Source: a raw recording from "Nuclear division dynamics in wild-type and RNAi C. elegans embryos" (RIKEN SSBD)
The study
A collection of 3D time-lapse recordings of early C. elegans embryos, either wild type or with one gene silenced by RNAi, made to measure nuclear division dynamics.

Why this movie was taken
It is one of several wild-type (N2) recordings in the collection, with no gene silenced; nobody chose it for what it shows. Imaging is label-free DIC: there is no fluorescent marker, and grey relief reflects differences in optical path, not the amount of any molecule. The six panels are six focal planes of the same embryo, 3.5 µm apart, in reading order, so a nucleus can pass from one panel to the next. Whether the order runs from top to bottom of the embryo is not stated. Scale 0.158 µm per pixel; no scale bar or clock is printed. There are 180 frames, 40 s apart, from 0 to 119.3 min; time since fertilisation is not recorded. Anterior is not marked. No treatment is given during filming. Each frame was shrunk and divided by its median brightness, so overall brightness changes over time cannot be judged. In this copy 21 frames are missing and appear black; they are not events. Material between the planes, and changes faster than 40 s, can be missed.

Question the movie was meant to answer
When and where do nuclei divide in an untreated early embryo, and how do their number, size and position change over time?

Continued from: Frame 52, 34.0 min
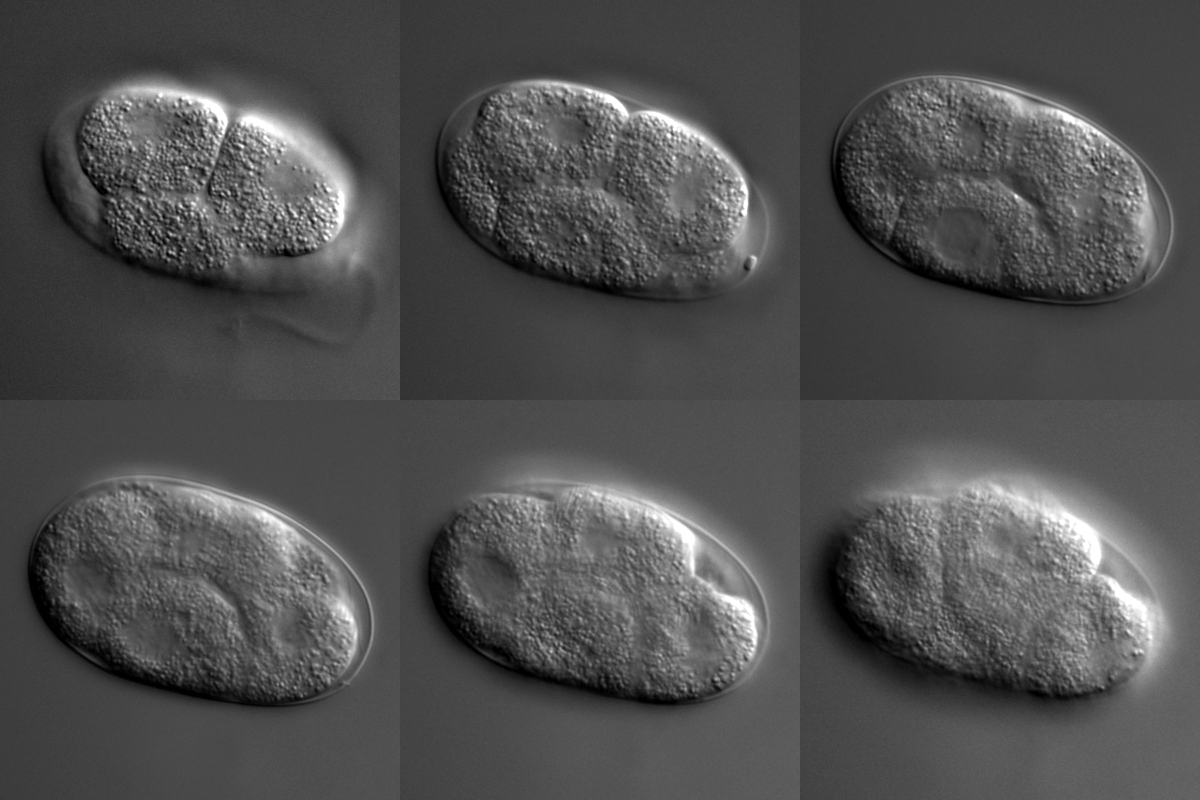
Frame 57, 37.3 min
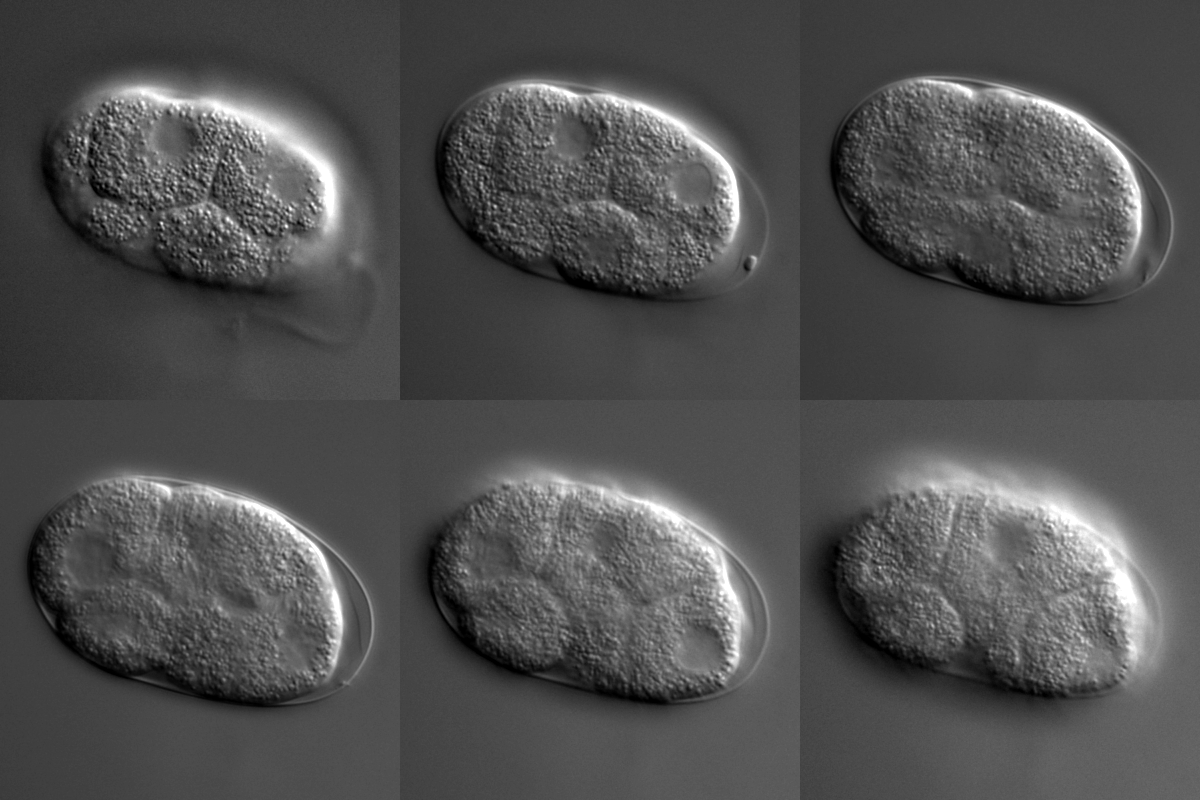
EMS has divided along the head-tail axis, while P2 lags behind. EMS's nucleus is still visible at 35.3 min. At 36.0 min a smooth zone lies lengthwise in its place, probably the spindle, so envelope breakdown fell about then. By 37.3 min a ventral cleft separates a rounded posterior cell, E, beside P2 from anterior MS. The split shows in near and deep planes, but the central connection may not be fully cut. In other work, Wnt and Src signalling from P2 turns the EMS spindle onto this axis and makes E the endoderm founder.

ABa's and ABp's divisions now look complete: each has one distinct nucleus near and one deep. ABpl's nucleus lies well anterior to ABpr's, and ABal's slightly anterior to ABar's, supporting the left–right names. The deep notch closes and transient blebs disappear, probably as the daughters relax and adhere.

P2's nuclear region remains recognisable and P2 has no furrow, leaving about seven cells.

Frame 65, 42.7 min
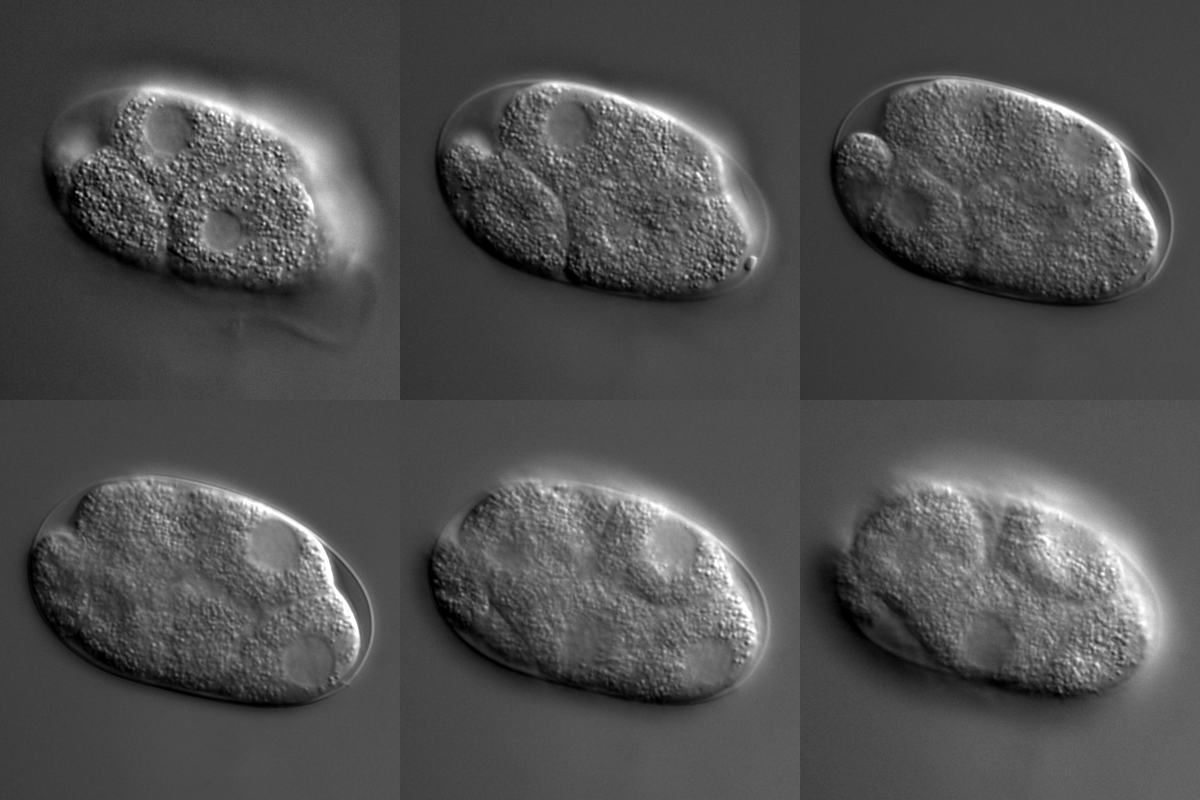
P2 has divided, bringing the embryo to eight cells, and the whole cell mass then rolls inside its shell. P2 is unfurrowed at 38.0 min; by 40.7 min a notch indents its posterior margin, and by 42.7 min a small rounded lobe at the pole, probably P3, stands apart from a larger deep dorsal cell, probably C. In other work, this unequal, PAR-dependent division leaves the germline in the smaller P3. Their nuclei are not yet clear enough to confirm completion.

Between 40.7 and 42.7 min the cells shift together: MS's nucleus rises into the first plane and E's cell comes nearer, ABpr's nucleus moves dorsally, ABar's sinks about two planes, and the deep nucleus tracked as ABpl moves to the former ventral side. The polar body and shell stay put, so this is a roll about the long axis rather than migration. P2's elongation and skewed packing within the compressed shell may have triggered it.

The four AB nuclei remain intact and large, so their next mitosis has not visibly begun.

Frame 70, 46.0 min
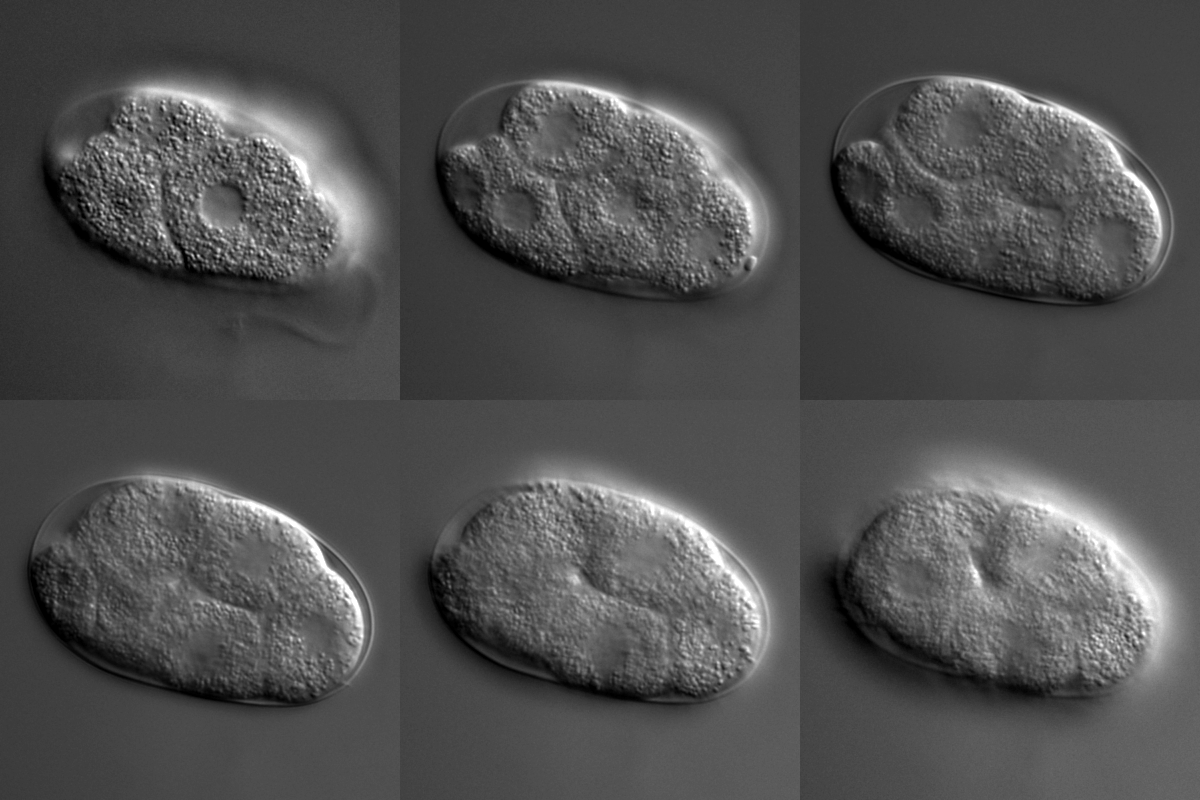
The four AB granddaughters are entering mitosis together, ahead of MS and E, about 15 min after their mothers' envelopes broke down. Their nuclei are still outlined at 44.0 min. ABpr's and ABar's rims blur by 45.3 min, and by 46.0 min all four nuclear sites are diffuse, so envelope breakdown is near or under way. No new AB furrow is visible. MS's and E's nuclei stay round and sharp, so their lineage keeps its slower clock.

P3's small nucleus becomes recognisable, and a smooth nuclear zone appears in deep C, supporting completed P2 division.

The roll continues more slowly. ABal's nucleus rises from the fourth and fifth planes to the second and third, ABpl's rises about a plane, ABpr's sinks, and MS's slides across the near face. The ventral MS and E thus lie on the near face with C deep, tilting the dorsoventral axis into depth.

The deepening pit between C and the AB cells follows their existing boundary, so it is probably a gap opened by cell rounding or rearrangement rather than a furrow.

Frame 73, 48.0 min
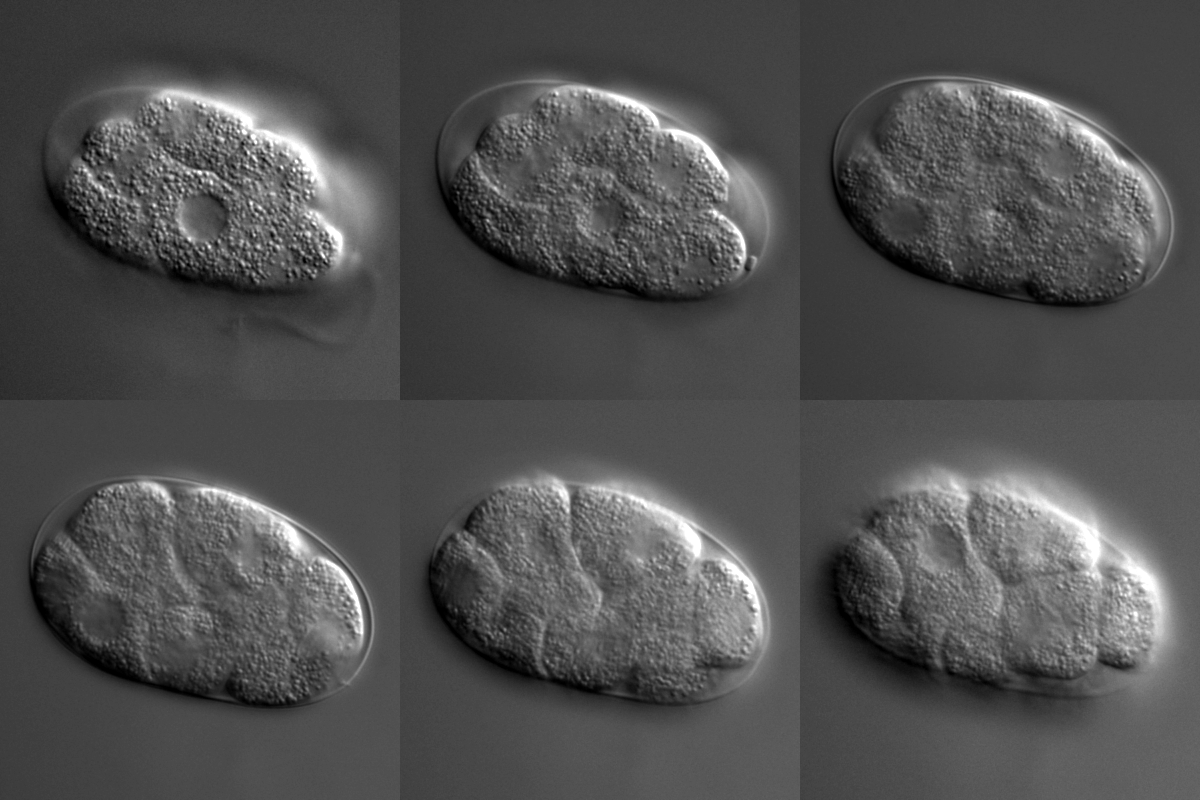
The four AB granddaughters are now cleaving in one synchronous round, taking the embryo from eight cells toward twelve. Their nuclear sites have no clear outlines at 46.7 min. By 47.3 min notches indent the margin near the anterior end, and a new boundary sets off an anterior lobe in the deepest plane. At 48.0 min lobes line the near and deep faces. Anaphase spindles probably triggered actomyosin rings in all four cells, although some boundaries may be older contacts reshaped, so I cannot confirm that each cleavage is complete.

MS keeps a sharp, slightly larger nucleus and E's remains visible, so both are still in interphase. C's nucleus is now distinct in the deepest plane, confirming that P2's division was completed. The pit beside C becomes a continuous boundary, supporting a cell contact rather than a furrow.

P3 and E shift about one to two planes deeper while MS stays near, so this is no longer simply a whole-embryo roll. Elongating AB cells are probably pushing them.

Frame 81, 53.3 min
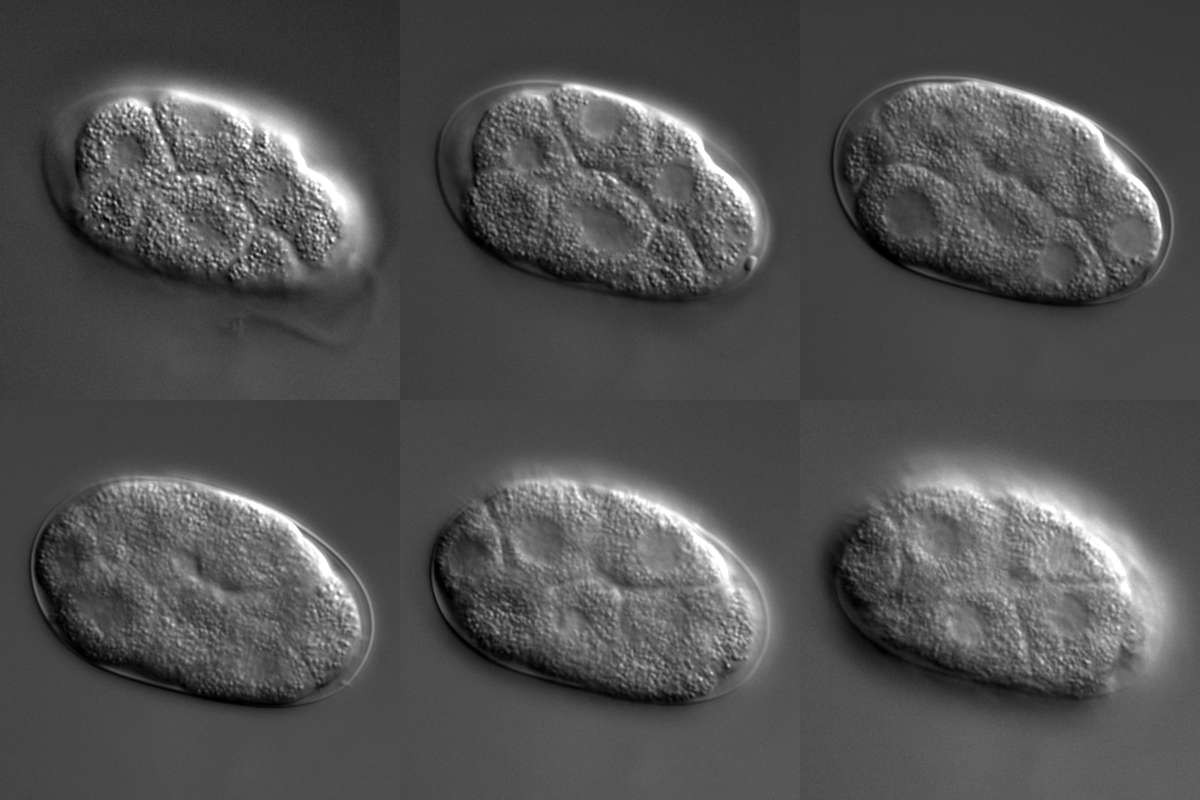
The AB lineage has completed its third synchronous round since AB itself was born, and the embryo is now at about twelve cells. Some AB daughter nuclei reappear by 48.7 min and most are recognisable by 50.7 min. By 53.3 min I can place about eight AB nuclei across the near and deep planes, besides MS, E, C and P3, so cleavage was probably completed in all four mothers.

MS is now probably entering mitosis. Its nucleus stays round and sharp to 50.7 min, but by 53.3 min it is a larger, elongated smooth zone with a blurred edge, about 17 min after EMS's envelope broke down. E keeps a large, outlined nucleus, so it lags slightly; neither cell has furrowed.

The anterior AB daughters also repack: the deep lobe withdraws from the last planes and a cell fills the near anterior tip, while the neighbouring near nucleus sinks about a plane. The deep clefts close, probably as post-mitotic cells soften, adhere and spread within the shell.

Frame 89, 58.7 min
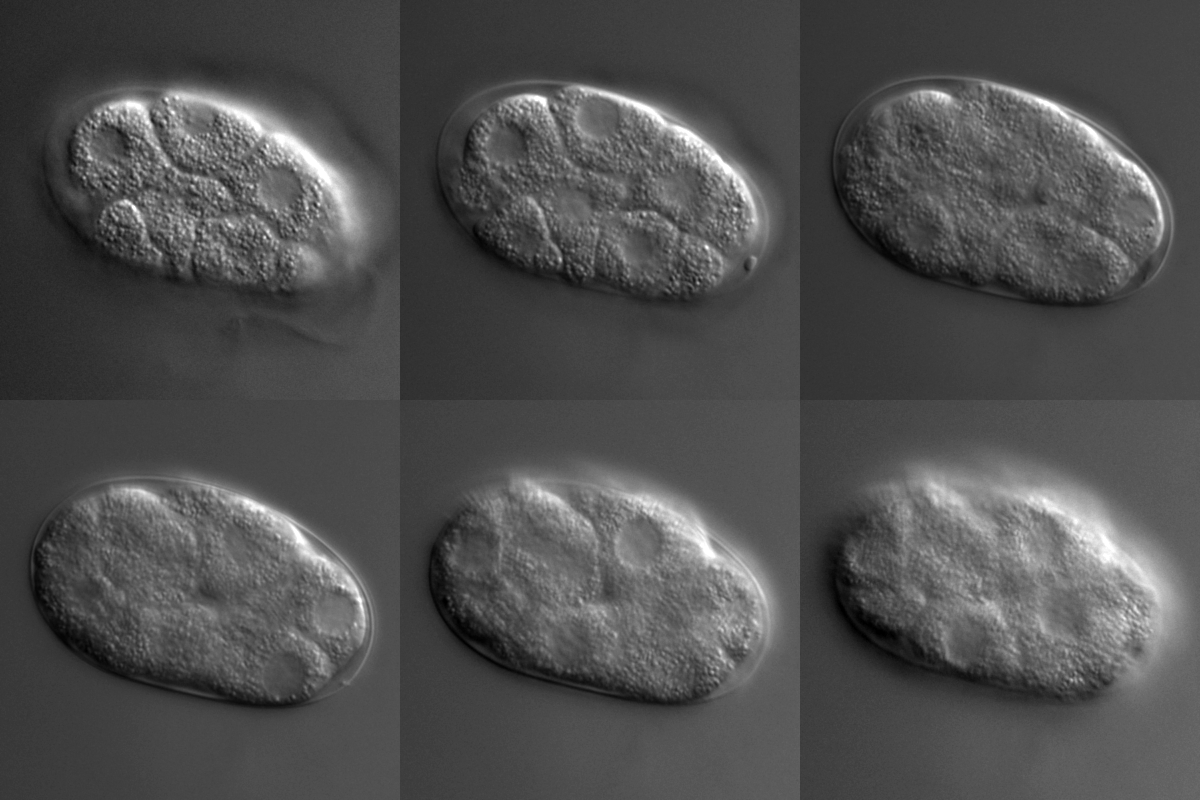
The mesendoderm lineage is dividing while the AB cells rest in interphase, taking the embryo from twelve cells to at least thirteen and probably fourteen. MS's nuclear outline is gone by 55.3 min, when its ventral margin indents. By 56.0 min a deep cleft parts anterior MSa from posterior MSp, confirming that the blurred zone at 53.3 min marked mitosis. The cleft flattens by 58.0 min, but the boundary and two nuclear regions remain, so the daughters have probably relaxed and adhered.

E follows closely: its large nucleus is lost by 55.3 min, and new boundaries isolate a small rounded posterior-ventral cell by 58.0 min. This is probably an E daughter, though its sister is not clearly resolved.

C comes next. It rounds up as its nuclear region enlarges to 56.7 min, then loses its outline by 58.0 min, suggesting envelope breakdown; cleavage is unproven. P3's nucleus remains recognisable, as expected for the slower germline. Two anterior AB nuclei sink about a plane, probably displaced by the MS division.

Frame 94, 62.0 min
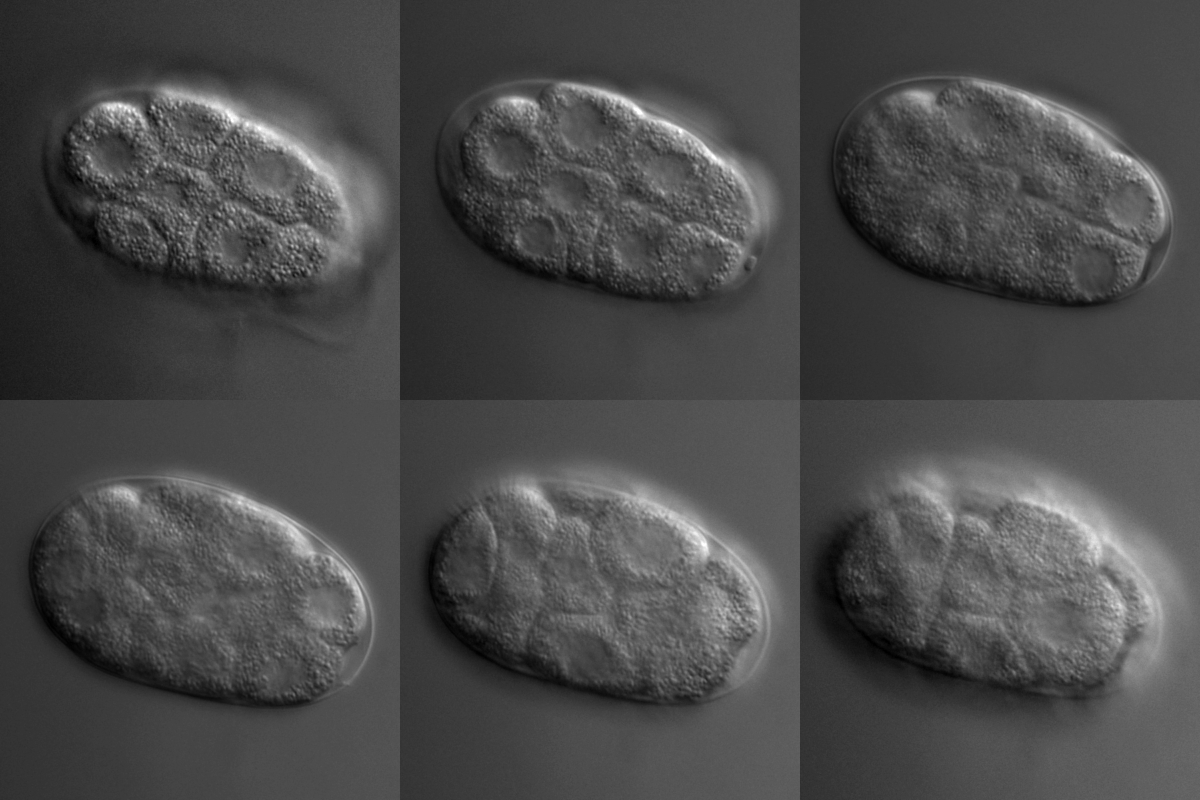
The embryo is mainly in interphase on its near face, where nuclei enlarge after the MS and E divisions while the AB cells approach their next mitosis. By 62.0 min the second plane shows about seven nuclear regions, several rounder and sharper than at 58.7 min, including those in the ventral row of MS and E descendants. This fits continued nuclear import in rebuilt envelopes. No near AB nucleus has clearly broken down, about 16 min after that lineage last entered mitosis.

Two neighbouring AB nuclei at the anterior pole become clearest one plane nearer, with a distinct boundary between their cells, undoing the sinking that accompanied the MS division. At the opposite pole P3's nucleus stays in the fifth plane and the posterior E daughter's in the fourth. The deep face reshapes faster. C's dorsal surface rounds out between 59.3 and 60.7 min, within about three minutes of losing its nuclear outline, while anterior AB cells bulge, their clefts sharpen, and the posterior margin draws away from the shell. C is probably cleaving and the AB cells rounding before mitosis. C's daughters cannot be separated confidently, so the count remains at least fourteen.

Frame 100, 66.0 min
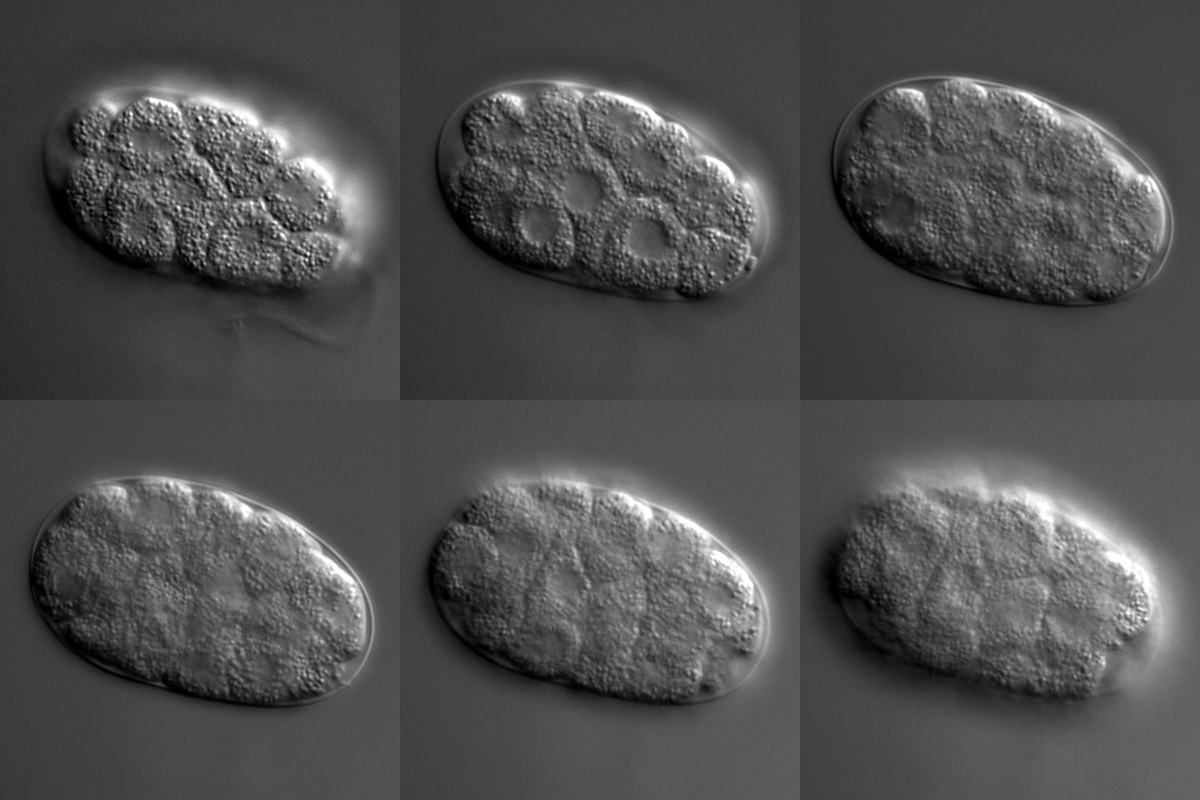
The AB lineage has entered its fourth synchronous round and is now cleaving from eight cells toward sixteen, while the MS and E descendants stay in interphase. On the near face the anterior AB cell leads slightly. Its nucleus is still smooth at 63.3 min but invaded by granules at 64.0, and a cleft sets off a rounded anterior lobe by 65.3. The posterior near nucleus remains recognisable at 64.0, is lost by 65.3, and a small posterior lobe is set off by 66.0. Breakdown to furrowing therefore takes about one to two minutes in each cell. Large deep nuclei fade over the same period, and the dorsal margin becomes scalloped through most planes, fitting near-simultaneous actomyosin furrowing. This AB cycle lasted about 17–18 min, against 15 before.

Three nuclei on the ventral side remain round and sharp. The central one's persistence suggests that it is mesendodermal rather than AB. P3's nucleus, deep at the posterior pole, is recognisable to 64.0 min and then loses its outline, so the germline cell has probably entered mitosis with the AB cells; it has not clearly cleaved. Completed AB cleavage would give about 23 cells, but crowding prevents a count.

